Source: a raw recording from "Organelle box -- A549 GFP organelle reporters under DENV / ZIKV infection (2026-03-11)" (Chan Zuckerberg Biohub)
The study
Live A549 human lung adenocarcinoma cells, each well carrying one GFP-tagged organelle marker, were imaged in 3D every 6 h on a spinning-disk confocal, either uninfected (two wells) or infected with Dengue or Zika virus. The collection lets organelles be compared across these conditions. With this marker there are 17 uninfected fields (wells A2, B2), 9 Dengue and 9 Zika.

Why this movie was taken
It is one uninfected control field, well A2; nobody chose it for what it shows. Left panel: GFP-tagged LAMP1, a marker for lysosomes, as the archive's maximum projection, which may not span the cells' whole depth; gamma 0.7, fixed contrast, and the brightest parts can saturate. Right panel: the same field in label-free phase, one plane, reconstructed from brightfield. 0.353 µm per pixel. Only 4 frames, at 0, 6, 12 and 18 h after the first frame; cells can move, divide or detach unseen between them. No correction for bleaching, drift or focus. Machine-predicted nucleus and membrane channels are not shown. Fields of one well may overlap and are not independent replicates.

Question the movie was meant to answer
Without virus, do the amount, brightness and distribution of the LAMP1 signal, and the cells' shape, number and position, change over 18 h, or stay the same?

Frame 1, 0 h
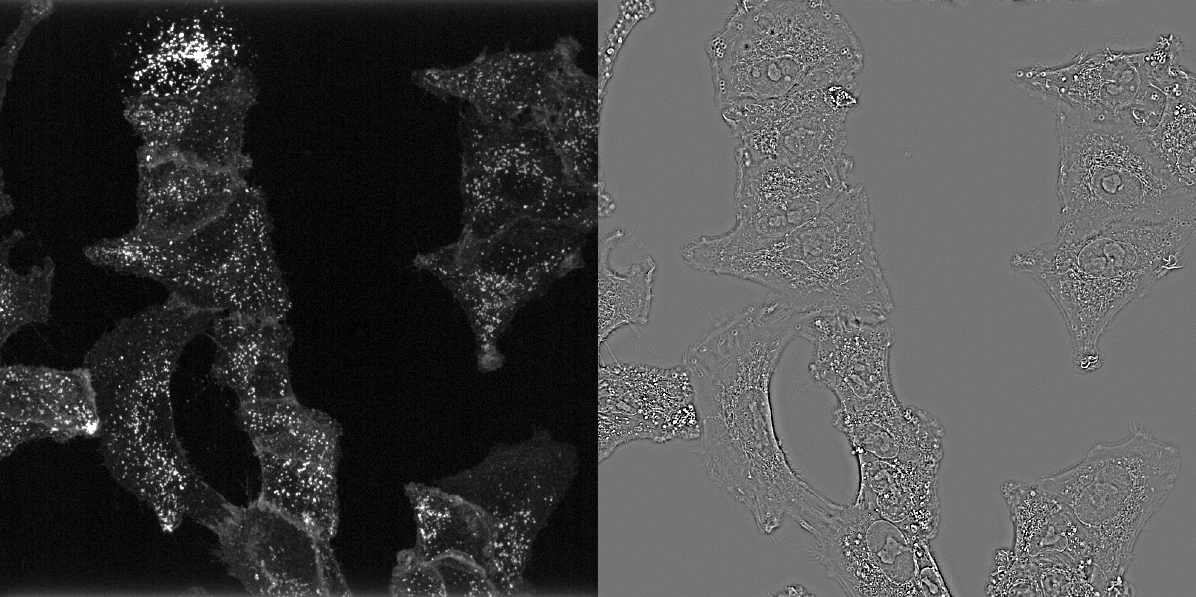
These uninfected A549 lung epithelial cells are spread and attached in a subconfluent culture, each holding a dispersed population of lysosomes. LAMP1 is a heavily glycosylated protein of the lysosomal limiting membrane; in HeLa cells most newly made copies travel from the Golgi to the plasma membrane and are then endocytosed to lysosomes [PMC13193097]. Lysosomes digest endocytic and autophagic cargo, and in other cells kinesins and dyneins move them along microtubules, outward or toward the nucleus, as nutrient state changes [PMC8938454]. The movie asks whether this system stays steady over 18 h without virus, as a baseline for Dengue and Zika.

LAMP1 marks hundreds of discrete puncta, gathered beside nuclei in some cells but reaching the margins and tapered tips in others, including a dense cluster at one granular cell's corner. Fainter LAMP1 outlines cell contacts and fine edge protrusions, consistent with a surface pool, perhaps increased by tagged-protein expression. One cell at the end of a chain has far brighter, crowded puncta, yet its flat margin is almost as dark as open substrate. That argues against simple overexpression and fits a larger lysosomal load or altered trafficking. Phase shows mostly flat cells with intact nuclei and nucleoli, joined into chains and islands with open substrate between them; small round bodies already stud a few tips and margins. None is clearly rounded for mitosis, and the free edges leave room to migrate.

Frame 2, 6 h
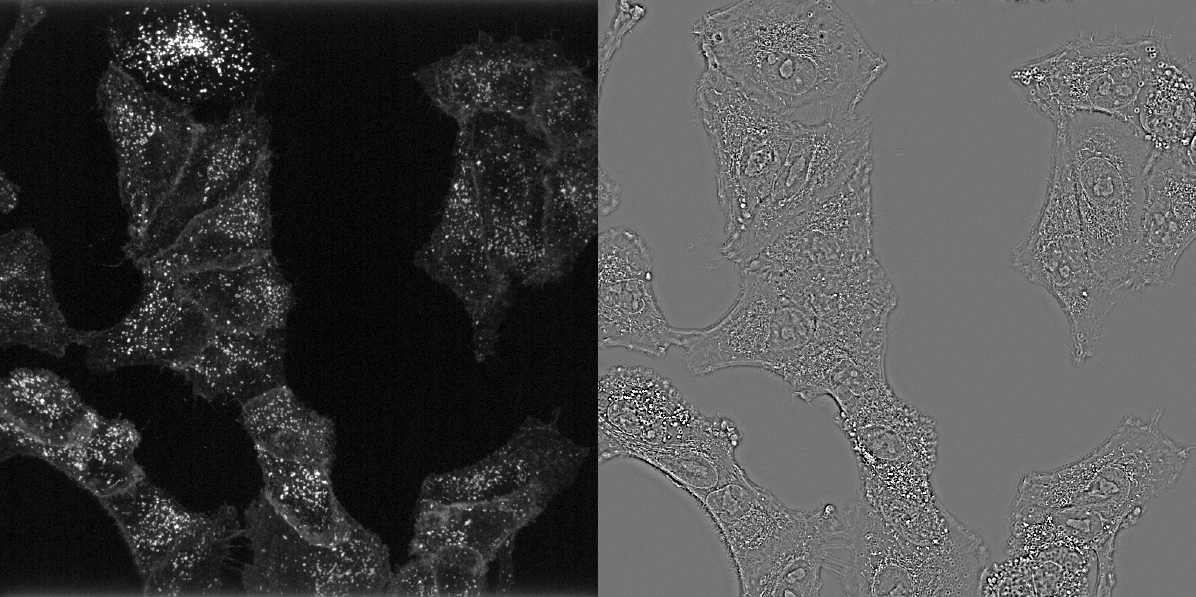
The uninfected cells remodel their sheet by migrating and changing neighbours, while keeping well-populated lysosomes. The large crescent cell no longer occupies its old position and the gap beside it has widened. Side-by-side cells now form a broader island above, a cell at the field edge has reached that island by a thin bridge, and a chain of cells lines the gap's far side. Actin-driven protrusion and contact turnover probably drive this. In the other island, phase shows one cell drawn into a compact, granular, nearly round form, perhaps before division, though retraction or stress could look the same. Six unseen hours make identities and parentage uncertain.

LAMP1 remains in discrete puncta with faint cell-contact outlines; the brighter puncta are about a tenth dimmer on average, too small a change to read alone. Its distribution shifts within cells: the dense corner cluster has loosened, its local LAMP1 falling by at least half although what is probably the same granular cell remains, and fewer puncta occupy the tapered tail in the other island. Lysosomes have probably been carried along microtubules as cells changed shape. The LAMP1-bright cell has spread wider, its puncta reaching farther around the nucleus, and it remains far brighter than its neighbours, so that difference lasts at least 6 h. Phase still shows mostly flat cells with intact nuclei.

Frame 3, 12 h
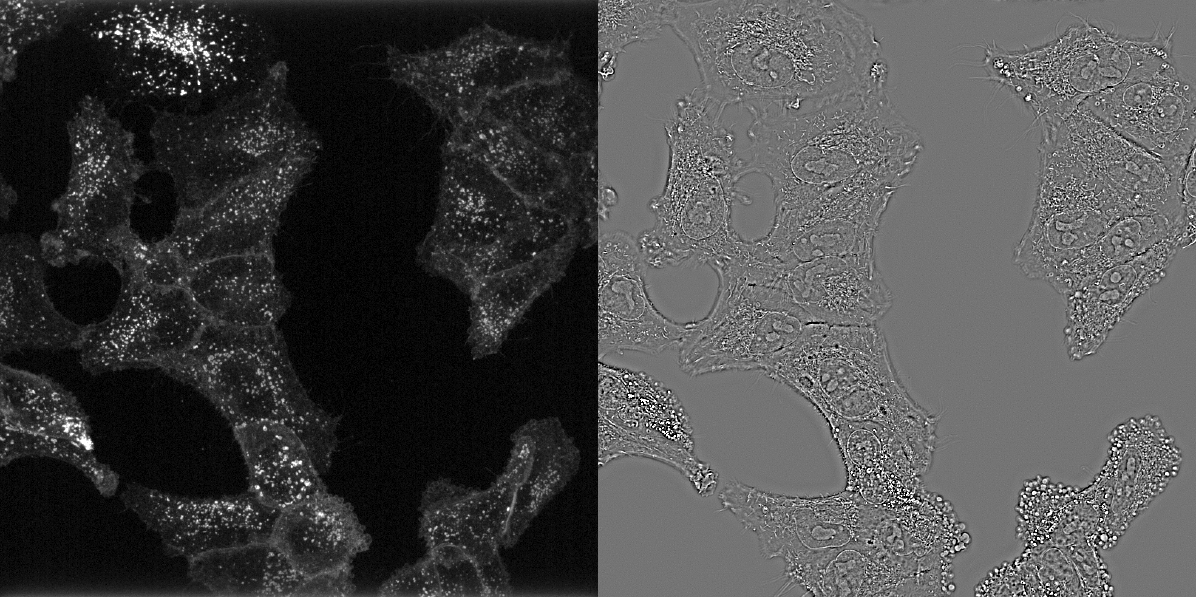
The uninfected cells keep remodelling their sheet, now loosening some contacts while holding others. In the central island, two cells that shared a long border have pulled apart, leaving a gap with a short protrusion reaching into it. The left-hand cell of that pair has met the cell at the field edge, enclosing a second gap above the older bridge. The lower-left chain has broken and ends in a tapered cell. Opposing traction during migration probably opens these gaps, though six unseen hours hide the sequence. Paired nuclei lie within one outline in a lower island cell, and again in the other island where the compact, nearly round cell stood at 6 h. Recent division would explain them, but none was seen and binucleate cells would look alike.

LAMP1 stays punctate, with the brighter puncta about a fifth dimmer than at 0 h but the diffuse signal unchanged. Lysosomes are also rearranged: they crowd again at the corner of the granular cell beside the tapered one, and ring the paired nuclei of the lower island cell. In the persistently LAMP1-bright cell they extend more widely, with a dense band beside the nucleus. Microtubule transport and shape change could both contribute.

The lower-right cells have narrowed, and their margins carry many round bodies in phase without matching bright LAMP1; such bodies have roughly doubled across the field since 6 h. These are probably surface blebs, perhaps from retraction or local stress; nuclei remain visible, so death is not established.

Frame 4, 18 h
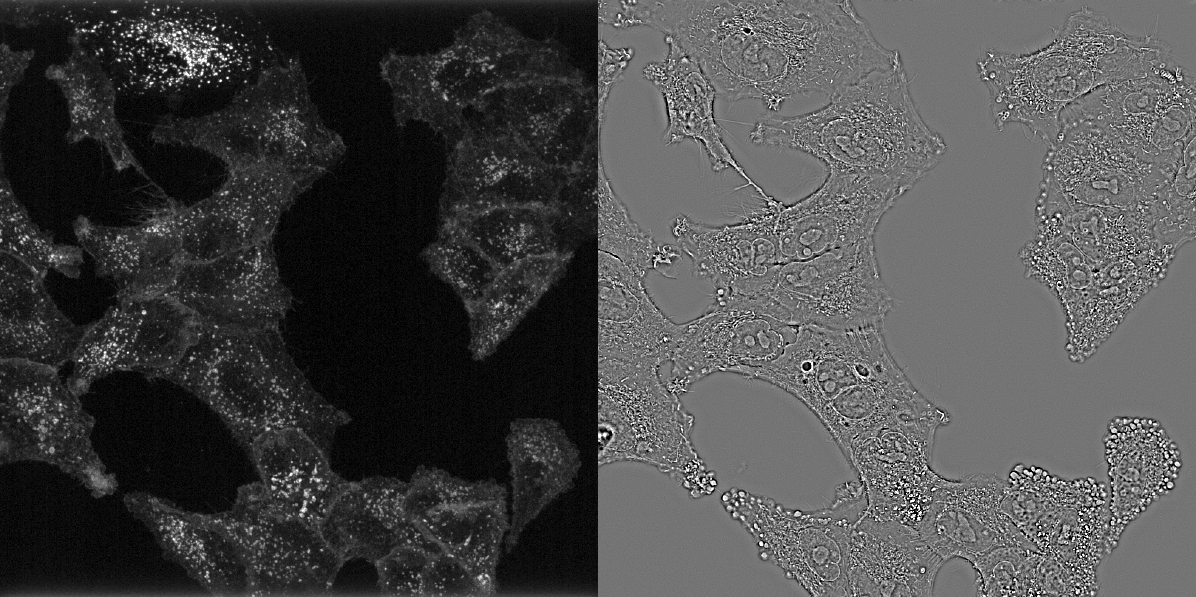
Between 12 and 18 h the uninfected cells keep breaking and making contacts. The left-hand cell's link to the field-edge cell is gone, so both gaps beside it have opened, while the older bridge below holds. A narrow cell above, perhaps the same one or a daughter, is tied to the island by one thin tether about 25 µm long. LAMP1 faintly outlines a fan of fine fibres at the tether's base, probably retraction fibres left as adhesions held while the cell body withdrew, although filopodia could look similar.

Of the lower-right pair, one cell now stands apart across a narrow cleft while the other adjoins the lower island. Round marginal bodies persist with nuclei intact, and appear on more cells, which makes rapid death less likely but leaves their cause open.

Lysosomes no longer crowd the lower-left corner. The granular cell is no longer distinguishable there and a flatter one occupies the place, so redistribution and replacement cannot be told apart. Across the field, leaving out the exceptionally bright cell, the brighter puncta have lost about a third of their peak signal and a quarter of their integrated signal since 0 h. The diffuse signal has not fallen, so uniform bleaching does not explain this alone. Cell cover has meanwhile grown from about 48 to 58% of the field and the summed punctate signal is nearly unchanged. The lysosomal LAMP1 pool may therefore be diluted over more cell area, though slight defocus and bleaching of long-lived lysosomal protein could contribute. The exceptionally bright cell stays bright, its puncta spread more widely than at 0 h.

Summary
LAMP1 sits in the membrane of lysosomes, which digest material taken up from outside or delivered by autophagy. These uninfected A549 cells keep discrete LAMP1 puncta for 18 h while their subconfluent sheet is rebuilt around them. At 0 h, flat cells form chains and islands. By 6 h the crescent cell has left its former position and side-by-side cells broaden the central island. At 12 h some contacts have parted, opening gaps, and paired nuclei suggest recent division. By 18 h a narrow cell is joined to that island by one tether, with probable retraction fibres at its base, while cells below have joined into a wider group. Actin protrusion, adhesion turnover and opposing traction probably drive these changes. Lysosomes change position with the cells: they crowd one granular cell's corner at 0 h, loosen by 6 h and crowd there again at 12 h. The exceptionally bright cell's puncta spread wider over the movie. Microtubule transport is a likely contributor. Puncta dim steadily, and round bodies line more cell margins at 12 and 18 h.

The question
This movie answers partly. Cell shape, position and contacts clearly change across all four frames, and cell cover rises from about 48 to 58% of the field. LAMP1 placement changes within cells. Leaving out the bright cell, the brighter puncta lose about a third of their peak signal and a quarter of their integrated signal, while diffuse LAMP1 per cell area and the field's summed punctate signal hardly change. Dilution over more cell area fits; bleaching and slight defocus may add. Three other uninfected fields dim by 25 to 46% in peak, and one Zika and one Dengue field by about a third, so dimming alone cannot be read as infection. Diffuse signal fell in some of those fields, so the cause may differ. Nuclei seem more numerous later and some are paired, but no division was seen and cells may cross the field edge. Uninfected cells are therefore not static, but one field cannot set the baseline.

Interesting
1. The exceptionally LAMP1-bright cell lacks the diffuse surface signal its neighbours show: its flat margin, plain in phase, is almost as dark as open substrate in every frame. A bright cell in the second uninfected well looks similar. Simple overexpression should raise surface LAMP1, so altered trafficking, lysosomal accumulation or autofluorescent storage material is possible. The missing surface pool is clear, its cause open. Test with unsaturated imaging, an untagged-cell control, surface LAMP1 staining and LysoTracker.

2. Round marginal bodies roughly double between 6 and 12 h and stay high at 18 h, without virus. A few are present from the start, and in three other uninfected fields they do not rise above their 0 h number, so the increase is local rather than a general effect of time. They could be blebs from retraction, crowding or light stress, and could be mistaken for viral damage. Their increase is clear, their identity uncertain. Test with a membrane dye, annexin V and propidium iodide, and wells left unilluminated.

3. Lysosomes crowd one granular cell's corner at 0 and 12 h but much less at 6 h, beside a patch of coarse granules visible in phase in all three frames. This is probably one cell with a recurring site. In breast cancer cells Rab7-dependent late-endosomal sorting of paxillin supports adhesion turnover [PMC5458201], so the cluster might serve detachment there, or might simply be compressed by the cell's shape. The clusters are clear, the function speculative. Test with minute-scale imaging of lysosomes and paxillin, with and without Arl8b depletion.

